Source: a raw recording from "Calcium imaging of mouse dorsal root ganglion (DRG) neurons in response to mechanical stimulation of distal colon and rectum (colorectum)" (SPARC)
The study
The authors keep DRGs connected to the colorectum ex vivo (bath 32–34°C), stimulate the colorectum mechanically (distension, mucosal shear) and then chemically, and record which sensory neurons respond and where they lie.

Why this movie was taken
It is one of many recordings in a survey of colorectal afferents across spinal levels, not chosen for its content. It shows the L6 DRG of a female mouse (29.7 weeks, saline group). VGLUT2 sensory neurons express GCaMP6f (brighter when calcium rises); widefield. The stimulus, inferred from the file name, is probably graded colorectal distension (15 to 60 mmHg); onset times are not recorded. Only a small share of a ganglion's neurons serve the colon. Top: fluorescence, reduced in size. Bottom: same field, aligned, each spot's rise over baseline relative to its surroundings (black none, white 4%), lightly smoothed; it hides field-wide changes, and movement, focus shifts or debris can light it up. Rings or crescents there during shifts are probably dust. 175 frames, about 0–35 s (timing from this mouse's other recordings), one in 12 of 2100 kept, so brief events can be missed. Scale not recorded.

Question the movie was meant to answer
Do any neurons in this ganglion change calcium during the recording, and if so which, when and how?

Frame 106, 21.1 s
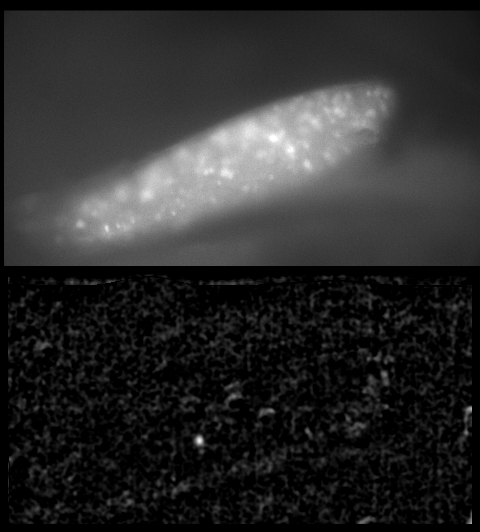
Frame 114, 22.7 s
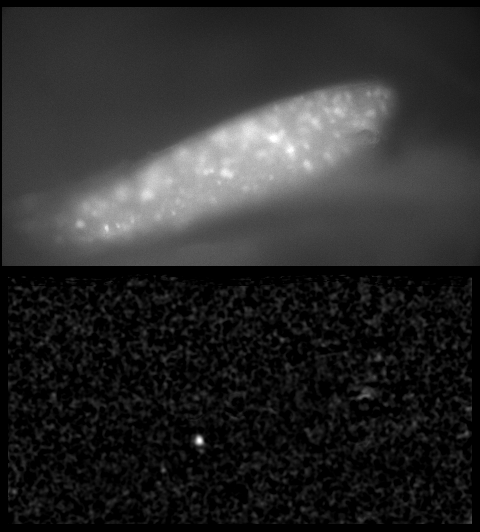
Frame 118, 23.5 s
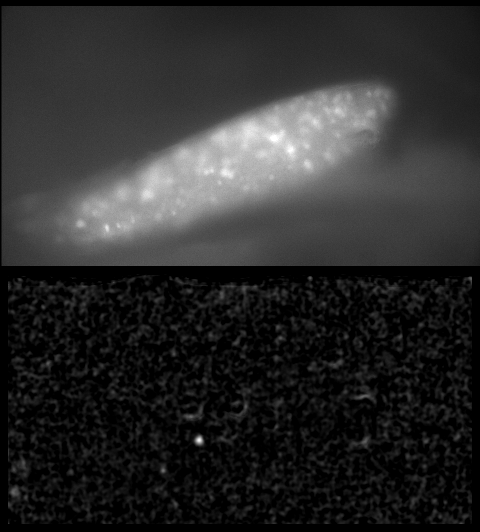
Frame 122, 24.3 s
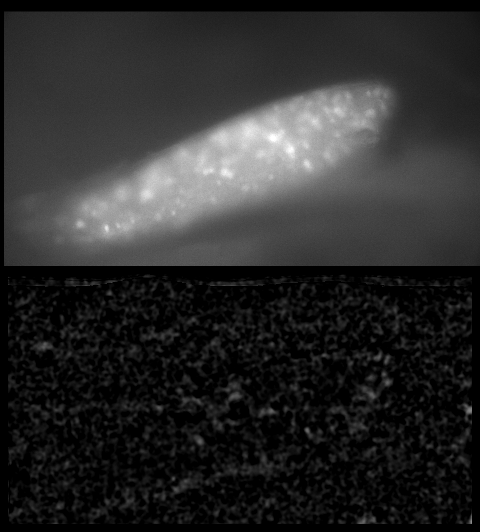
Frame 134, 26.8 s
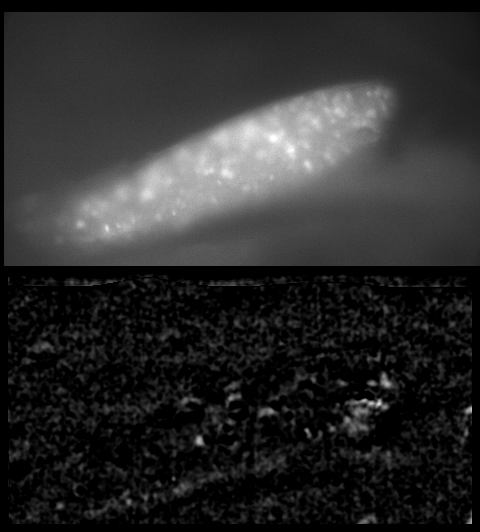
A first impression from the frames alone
One neuron ignores the first two pulls, then fires through the third and fourth. Frames: this soma shows no secure rise after pulls 1 and 2. It climbs from about 18.9-19.3 s to roughly 5%, dims before pull 4, rises again from about 24.7 s and is nearly lost by 30.2 s. It stays round and in place while the neighbouring arcs hold, vanish and return, so dust explains it poorly. Established: stretch-sensitive colorectal afferents differ in pressure threshold. Inference: if the pulls are 15, 30, 45 and 60 mmHg, this cell is recruited between the second and third pressures, as a high-threshold, slowly adapting afferent would be. Its place shows no clear response in two other recordings of the ganglion, so repeatability is the open point.

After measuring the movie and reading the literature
One nerve cell answers only the stronger stretches
In a mouse sensory ganglion still attached to the bowel, one cell stayed dark during the first two of four increasingly strong tissue pulls and brightened by about 5% and 3% during the third and fourth, as a known type of high-threshold bowel stretch sensor would, but it did not clearly do so again in two further recordings.

One cell in one of three recordings of this ganglion answers two of four steps. It does not clearly repeat in the other two, and the tests that would fix its threshold (a pressure record, shuffled pressures, a passive nerve tug) cannot be run on these files.

The ganglion is still tied to the bowel, so each distension tugs it. I used the tug as a stimulus clock: the alignment border shows four steps of about 5 s, each larger than the last. This fits the laboratory's series of 15, 30, 45 and 60 mmHg, but the pressures here are inferred.

Against that clock, one round cell body in mid-ganglion behaves as the first reader said. In raw fluorescence over its surroundings it averages 0.1% and 0.0% in the first two steps (baseline scatter 0.3%), then 3.2% and 2.4%. It peaks near 4.9% and 3.4%.

Timing separates biology from movement. At step 3 the tissue moves at 17.6 s and holds still, yet the cell is flat until about 19 s, then climbs for three seconds; after release it stays bright for about a second. Eleven other sites listed in this movie also follow steps 3 and 4, but within 0.2 s, as moving edges do. This cell alone lags by 1.2 s, and none of 145 time shifts of its trace fits as well. It is not a product of display smoothing, and frame thinning cannot make a five-second rise. Focus does worsen slightly at steps 3 and 4, and at step 4 a moving edge gives a larger peak than the cell. I take a calcium signal as very likely.

What it means is less secure. A high-threshold stretch afferent is the simplest reading. The nearest paper, PMC6513768, classed 18.2% of L6 colorectal afferents as high-threshold muscular, and the source paper defines them as responding only at 30, 45 and 60 mmHg. This cell starts one step later, a small variation, so nothing of substance is new. "Slowly adapting" cannot be claimed: the indicator takes 1-2 s to recover, and large transients do not measure firing. The weaker fourth response is no evidence of fatigue.

The main evidence against a fixed threshold is Lyr3, nearly the same plane: -0.17% at step 3, and early in step 4 a 0.8% rise smaller than that trace's own drift. Lyr2 is flat but probably another plane. Some neighbours fire off the schedule, so coincidence is possible, though two on/off pairs argue against it. Because the steps only ascend, pressure and history are confounded, and nerve traction is not excluded.

Conclusion: observation confirmed; interpretation plausible but resting on one cell in one series, of a type already published.

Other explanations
1. Movement or focus. For: sharpness falls 1.1% at step 3 and 2.6% at step 4; many edges in this movie follow the steps. Against: those edges follow at 0-0.2 s, this cell at 1.2 s; it outlasts release and is smaller at the larger displacement. About 3%.
2. Dust on the optics. For: arcs nearby. Against: arcs switch with displacement; this spot is round, tissue-fixed, delayed. About 1%.
3. Sporadic firing that coincides with steps 3 and 4. For: in Lyr3 a cell at (194,196) bursts at 22-35 s, and here a cell at (113,312) rises after the last step; no clear repeat. Against: two on/off pairs; 0 of 145 shifts match. About 10%.
4. Direct traction on nerve or axon. For: displacement grows with the steps. Against: Lyr3 is also moved in four steps without clear response; the lag. Not excluded; about 10%.
5. Stimulus history rather than pressure threshold. Steps only ascend, so order and pressure are confounded. Not excluded; about 15-20%.
6. Desensitisation at step 4. Focus is worse there, and the authors state that large GCaMP6f transients do not measure activity reliably, so no conclusion.

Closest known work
PMC6513768 (opened), nearest: same mouse line, ex vivo design, L6 and four 5-s pressures; 791 afferents, 18.2% of L6 afferents HT-muscular (threshold above 20 mmHg), clustered caudally. Same: a stretch-sensitive L6 soma silent at low pressure. Different: onset here at the third step, one step above the lowest noxious pressure, with pressure inferred; ganglion orientation unknown, so the caudal claim cannot be tested. Nothing of substance is left as new.
PMC7991386 (opened): same protocol and class definition.
PMC3791392 (opened at keyword passages only): stretch-activated endings in mouse colon, calcium imaging; related, different measurement.
PMC4220011 (not opened; search abstract only): NaV1.9 and colonic mechanosensation; background.

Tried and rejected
Projection, averaging or excerpting: the display panel's smoothing did not create the event, which is in the raw ratio. One frame in 12 is kept, so events far shorter than 0.2 s at steps 1 and 2 could be missed; a GCaMP6f transient of about 1.3 s would span about six kept frames, so the sustained difference between steps is not made by excerpting, though single weak spikes under about 1% would be lost in noise. Saturation, bleaching, field-wide change: rejected (ring flat, soma below 200 of 255). Registration slip: residual shifts stay near 0.2 px. Lyr3 with a full ring was contaminated by dust about 11 px away, so I repeated it with a one-sided background. Weak Lyr3 rise at 24.5-25.7 s: 0.8-1.0%, exceeded by 0.9% of nearby pixels but below that trace's drift; not counted. T13 and S1 distension movies: top candidates follow displacement or lie on edges and pigment, so not used. Lyr2 and Lyr3 as simultaneous planes: displacement sizes and drifts differ between files, so probably separate trials (inference).

